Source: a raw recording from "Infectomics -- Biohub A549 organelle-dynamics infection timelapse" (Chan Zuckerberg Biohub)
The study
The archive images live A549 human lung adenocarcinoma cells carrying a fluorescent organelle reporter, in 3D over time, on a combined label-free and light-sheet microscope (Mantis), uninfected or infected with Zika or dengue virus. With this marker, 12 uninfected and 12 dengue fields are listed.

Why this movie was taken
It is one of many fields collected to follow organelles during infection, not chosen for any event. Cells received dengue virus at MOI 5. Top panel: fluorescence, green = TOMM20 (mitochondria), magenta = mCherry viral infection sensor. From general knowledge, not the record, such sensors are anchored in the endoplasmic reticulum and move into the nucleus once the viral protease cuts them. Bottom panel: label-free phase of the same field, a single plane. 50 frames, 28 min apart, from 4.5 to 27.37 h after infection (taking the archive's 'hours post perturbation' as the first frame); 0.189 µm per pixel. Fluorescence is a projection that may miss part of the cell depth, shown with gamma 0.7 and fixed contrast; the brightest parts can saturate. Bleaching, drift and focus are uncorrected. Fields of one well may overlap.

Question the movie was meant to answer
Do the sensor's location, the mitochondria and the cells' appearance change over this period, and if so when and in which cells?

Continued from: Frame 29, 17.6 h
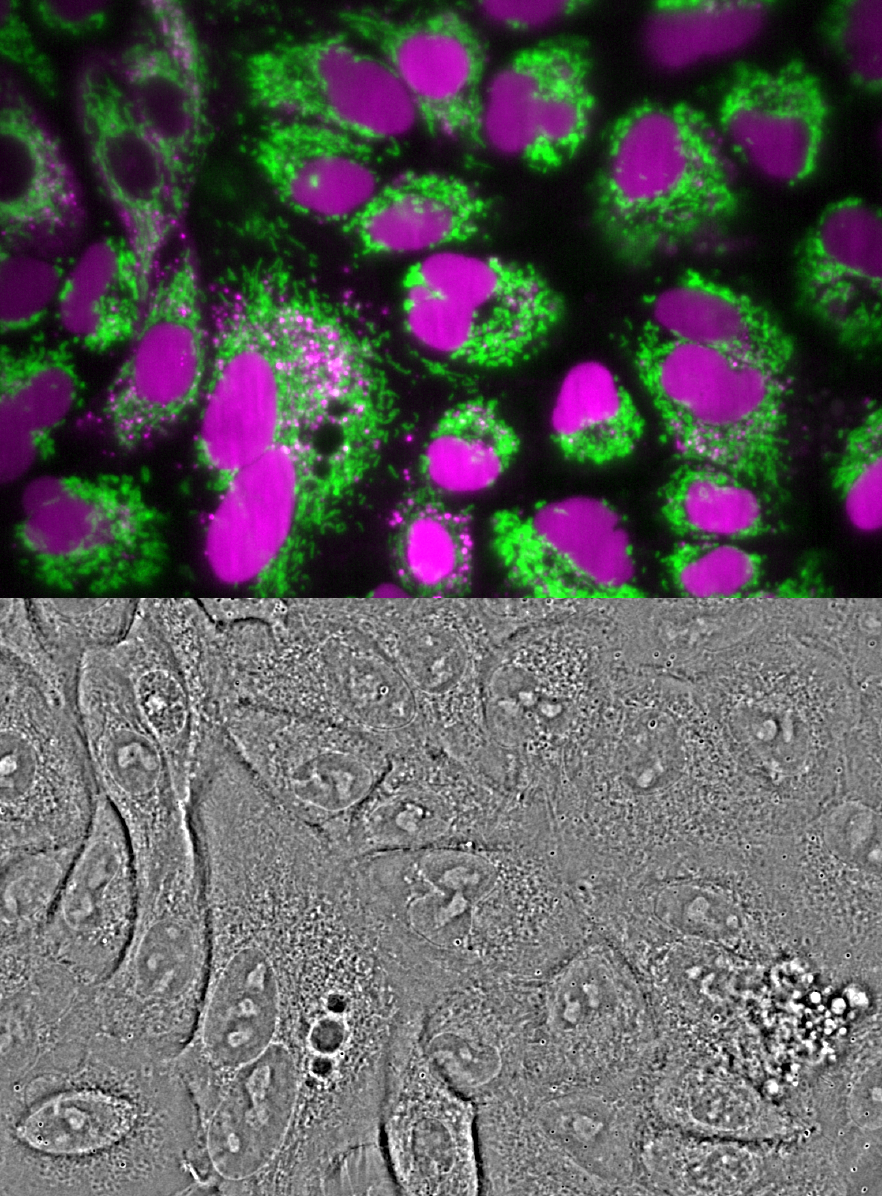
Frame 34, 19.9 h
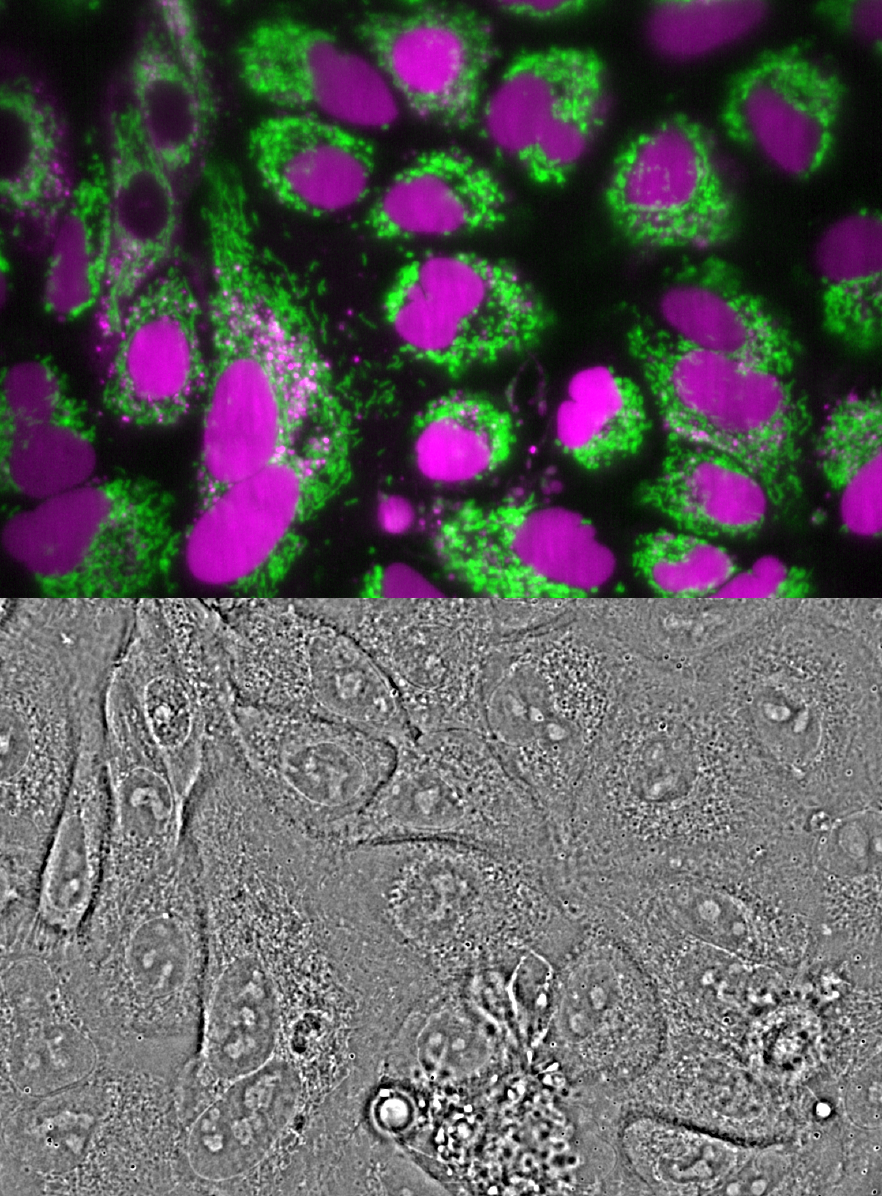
The puncta-rich cell at the lower edge dies after all, so its earlier compaction probably was an early sign. By 18.0 h it has broken into a cluster of refractile bodies, and its nuclear mCherry has fallen to a diffuse trace, suggesting the nuclear envelope and plasma membrane failed within one frame interval. The mCherry-filled sphere beside the remains from 19.0 h could be an apoptotic body or come from another cell outside the field. By 19.9 h the remains are wider, with large, thin-walled blebs, perhaps secondary necrosis. This is the second death in a cell with strong nuclear sensor, but many equally bright cells survive.

The binucleate cell's row of vacuoles shrinks to an irregular remnant, so vacuolation there was reversible rather than a step to death. A separate pair swells farther from the nuclei at 18.0–19.0 h and fades by 19.4 h, so vacuoles form and resolve at different places in the same cell. It narrows by drawing in its right flank, while its mitochondria stay threadlike. The compact cell to the right of the debris, one of the oval cell's two daughters, has a more indented, very bright nucleus, cause unclear. Two upper-left nuclei still exclude mCherry, with no sign of protease activity.

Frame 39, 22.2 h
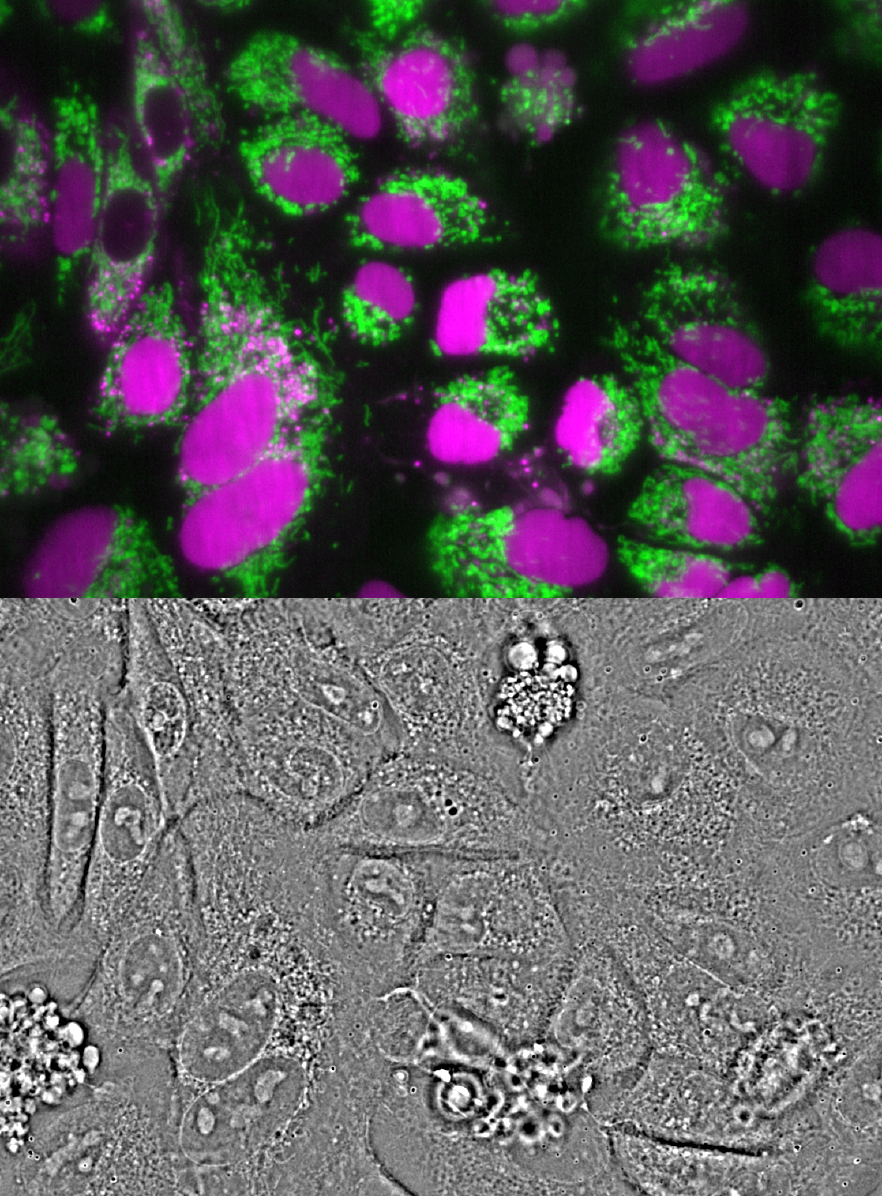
Death and division continue side by side among sensor-positive cells. The upper central cell with mitochondria gathered in its nuclear notch, the lobed cell followed earlier, is still flat at 21.3 h, but by 21.8 h it has shrunk and blebbed, and by 22.2 h it is a refractile cluster. At the left edge, a cell with a two-part nucleus collapses similarly between 21.8 and 22.2 h. Both remains lose most nuclear mCherry yet keep TOMM20 clumps, as expected if soluble sensor leaks while mitochondrial membranes linger. Neither had the brightest nuclear sensor, so brightness alone does not predict death.

The brighter compact cell between them, whose mitochondria had earlier ringed a zone beside its two-lobed nucleus, divides: a sphere at 20.4 h with punctate mitochondria, then two daughters by 20.8 h that reimport mCherry. One daughter is larger with a much brighter nucleus, perhaps through unequal partitioning.

The sphere beside the older debris loses mCherry after 20.8 h, probably as its membrane leaks. The binucleate cell vacuolates again: one vacuole swells away from its nuclei from 20.4 to 21.3 h and has collapsed by 21.8–22.2 h, while the cell survives. Two upper-left nuclei still exclude sensor.

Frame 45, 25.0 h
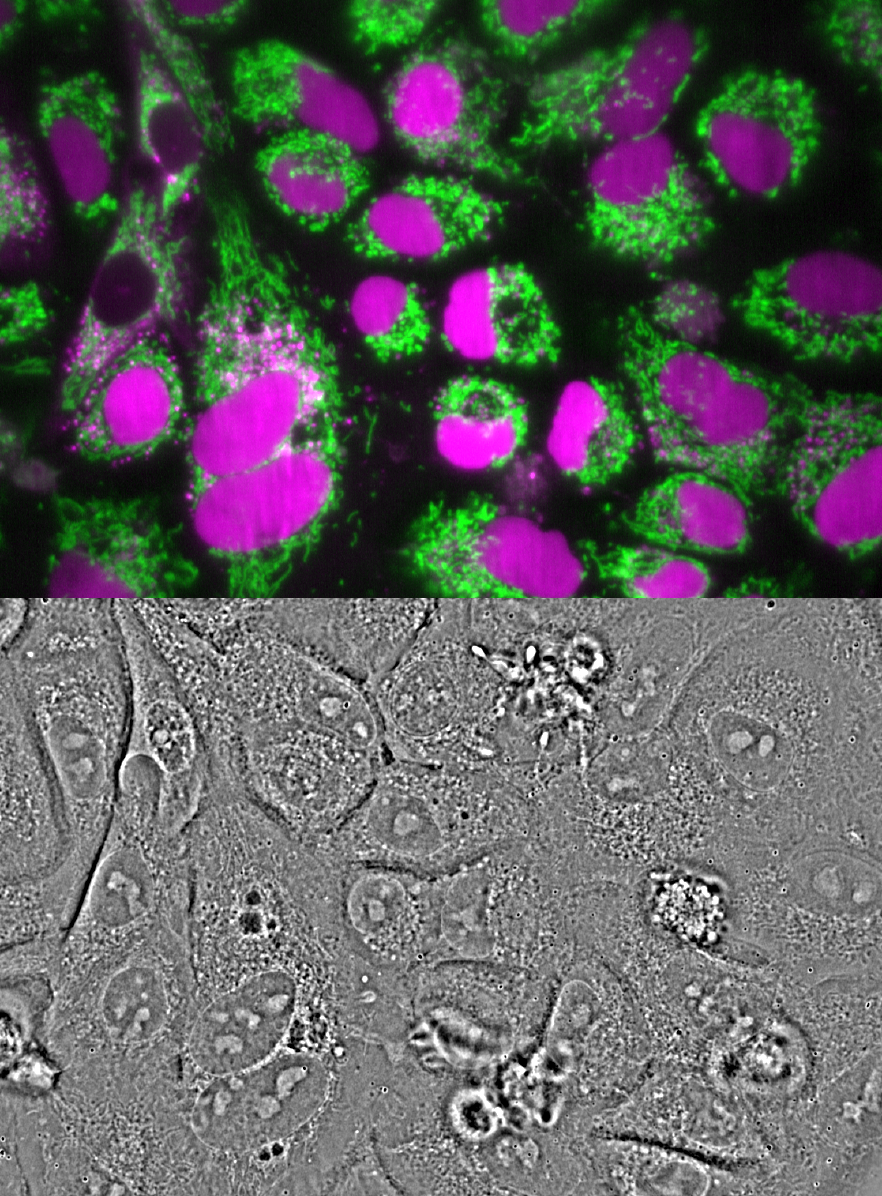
The brightest sensor-positive cells in the centre are organised around a compartment beside the nucleus. In the cell just above the older debris, the nucleus flattens into a cap over about 22.2–24.1 h, while mitochondria form a ring around a zone poor in TOMM20. Its neighbour above shows similar geometry, and mitochondria fill the nuclear indentation of the compact cell to its right. These cells have all divided: the cap cell and the compact cell are the oval cell's daughters, and the neighbour above was born at 20.8 h. Its mother already had such a zone at 12.4–13.4 h, so the arrangement is not only a late one. In other work dengue and Zika condense ER into a doughnut-shaped compartment around the centrosome that distorts the nucleus (PMC8699624). That is a plausible cause here, but an ordinary centrosome–Golgi region after division, or a vacuole, could do the same.

A dimmer-nucleus cell at the right dies. It is flat at 23.2 h and a refractile cluster by 23.6 h, with most nuclear mCherry lost. Its TOMM20 clump fades by 25.0 h, so mitochondrial signal outlasts the soluble sensor, and death still does not track sensor brightness.

The binucleate cell forms vacuoles again from about 23.6 h, large by 25.0 h, yet keeps threadlike mitochondria. The two upper-left nuclei show no clear release, though the upper one takes on a faint haze.

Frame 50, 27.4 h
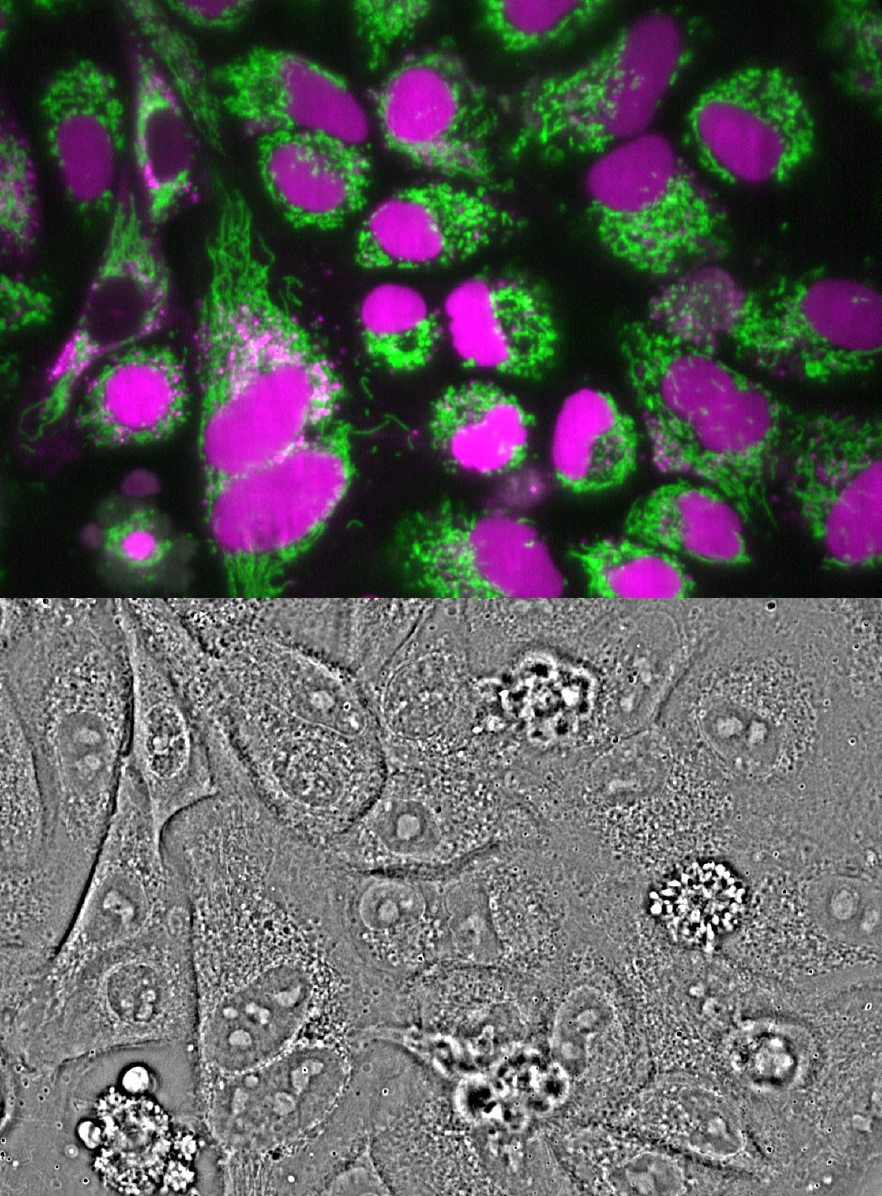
Another sensor-positive cell dies, below the cell to the left of the binucleate one. It is flat at 26.0 h and blebbed by 26.4 h, then contracts through 27.4 h. Unlike most earlier remains, it keeps a shrinking, bright mCherry core, probably a condensed nucleus, with mCherry also in separate blebs. Its membranes may therefore still hold soluble protein, as in early apoptosis, while TOMM20 becomes clumped and hazy.

The perinuclear compartment is dynamic. In the cell above the older debris, the TOMM20-poor zone shrinks from 26.0 h and the capped nucleus becomes kidney-shaped. The small cell left of the ringed neighbour, its sister from the 20.8 h division, keeps a round nucleus with mitochondria cupped on one side, so sisters need not share the indented shape. Replication membranes remain only one candidate.

The binucleate cell's vacuoles peak near 25.5 h and shrink again by 26.4–27.4 h while its mitochondria stay threadlike. Two upper-left nuclei still lack clear sensor release, the upper with a faint haze, and the lower one's cell concentrates sensor in its tail. That lower cell is the sister of the bright-nucleus cell beside the binucleate one, so the two differ strongly nearly 20 h after their division. Overall, nuclear sensor rose from about 8–10 h in most cells, but predicted neither one mitochondrial shape nor death.

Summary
Dengue protease made on ER membranes should cut the sensor and free mCherry to enter nuclei, while TOMM20 follows the mitochondria. At 4.5 h most nuclei excluded mCherry or held a faint haze, with sensor in cytoplasmic puncta. Nuclear mCherry rose tentatively by 8.2 h, more convincingly by 10.1 h, and strongly to about 14–16 h in the centre and right, then largely levelled off in many cells. Left-hand cells lagged, and two upper-left nuclei still showed no clear release at 27.4 h. One of these is the sister of a cell that became strongly positive after 14 h. Cells kept dividing to at least 20.8 h, including several with nuclear sensor, which dispersed at mitosis and returned to daughter nuclei. Deaths began at 15.7 h and recurred to 26.4 h; most remains lost nuclear mCherry within one or two frame intervals, while TOMM20 often lingered. The binucleate cell filled both nuclei with sensor yet kept threadlike mitochondria and survived repeated vacuolation. Some bright central cells formed mitochondrial rings beside indented nuclei, one at 12.4–13.4 h and others after 22 h.

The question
Sensor location clearly changes: 4.5, 10.1 and 15.7 h show nuclear gain in most cells, in both nuclei of the binucleate cell, but not in the two upper-left cells. The area of the field filled by bright nuclear-type mCherry rises from about 0.2% to 7%, mainly between 12 and 14 h. Two other dengue fields of this well rise too, to about 5%, while three uninfected fields stay below 1% without a trend. Sensor expression or leakage in culture alone therefore does not explain the gain. Puncta and one-sided mitochondrial clumps also occur in uninfected cells, so neither marks infection. Mitochondria change cell by cell, without one shared response. Appearance changes through division, vacuolation (17.6 h) and death (15.7, 18.0, 21.8, 22.2, 23.6, 26.4 h). Refractile remains accumulate in the dengue fields, though only modestly in one, but not in the uninfected ones, so the deaths are probably linked to infection, although sensor brightness did not predict which cells died. The fields come from one well per condition, and viral antigen was not stained.

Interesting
First, bright central cells develop a TOMM20-poor zone that indents the nucleus. The clearest late cases are daughters of cells that divided at 14.3 or 20.8 h, and one mother had the zone at 12.4–13.4 h. Dengue and Zika can condense ER into a doughnut-shaped compartment around the centrosome that distorts the nucleus (PMC8699624), but a centrosome–Golgi region after division could look alike. I am confident of the geometry, not its identity; staining for dsRNA, NS3, Golgi and centrosomes in infected and uninfected sisters would test it.

Second, two sisters born at 7.8 h diverge: one nucleus fills with sensor from about 14 h, the other stays dark to 27.4 h, about a tenth as bright. The mother may have been uninfected and only one daughter infected later, viral components may have been shared unequally, or one daughter may have suppressed the virus. In contrast, the oval cell, already positive, divides at 13.8–14.3 h and both daughters are positive. The divergence is clear, its cause unknown; tracking sisters and then staining viral RNA, with a protease-dead sensor, would test it.

Third, the binucleate cell's vacuoles swell and shrink several times, at 14.3–15.2, 17.1–18.0, 20.4–21.3 and 23.6–25.5 h, at different places. Smaller vacuoles also lie beside the nuclei of an uninfected binucleate cell, so this may be endolysosomal swelling or macropinocytosis that infection does not cause. Reversibility is clear; dextran uptake and LAMP1 or ER markers would identify them.

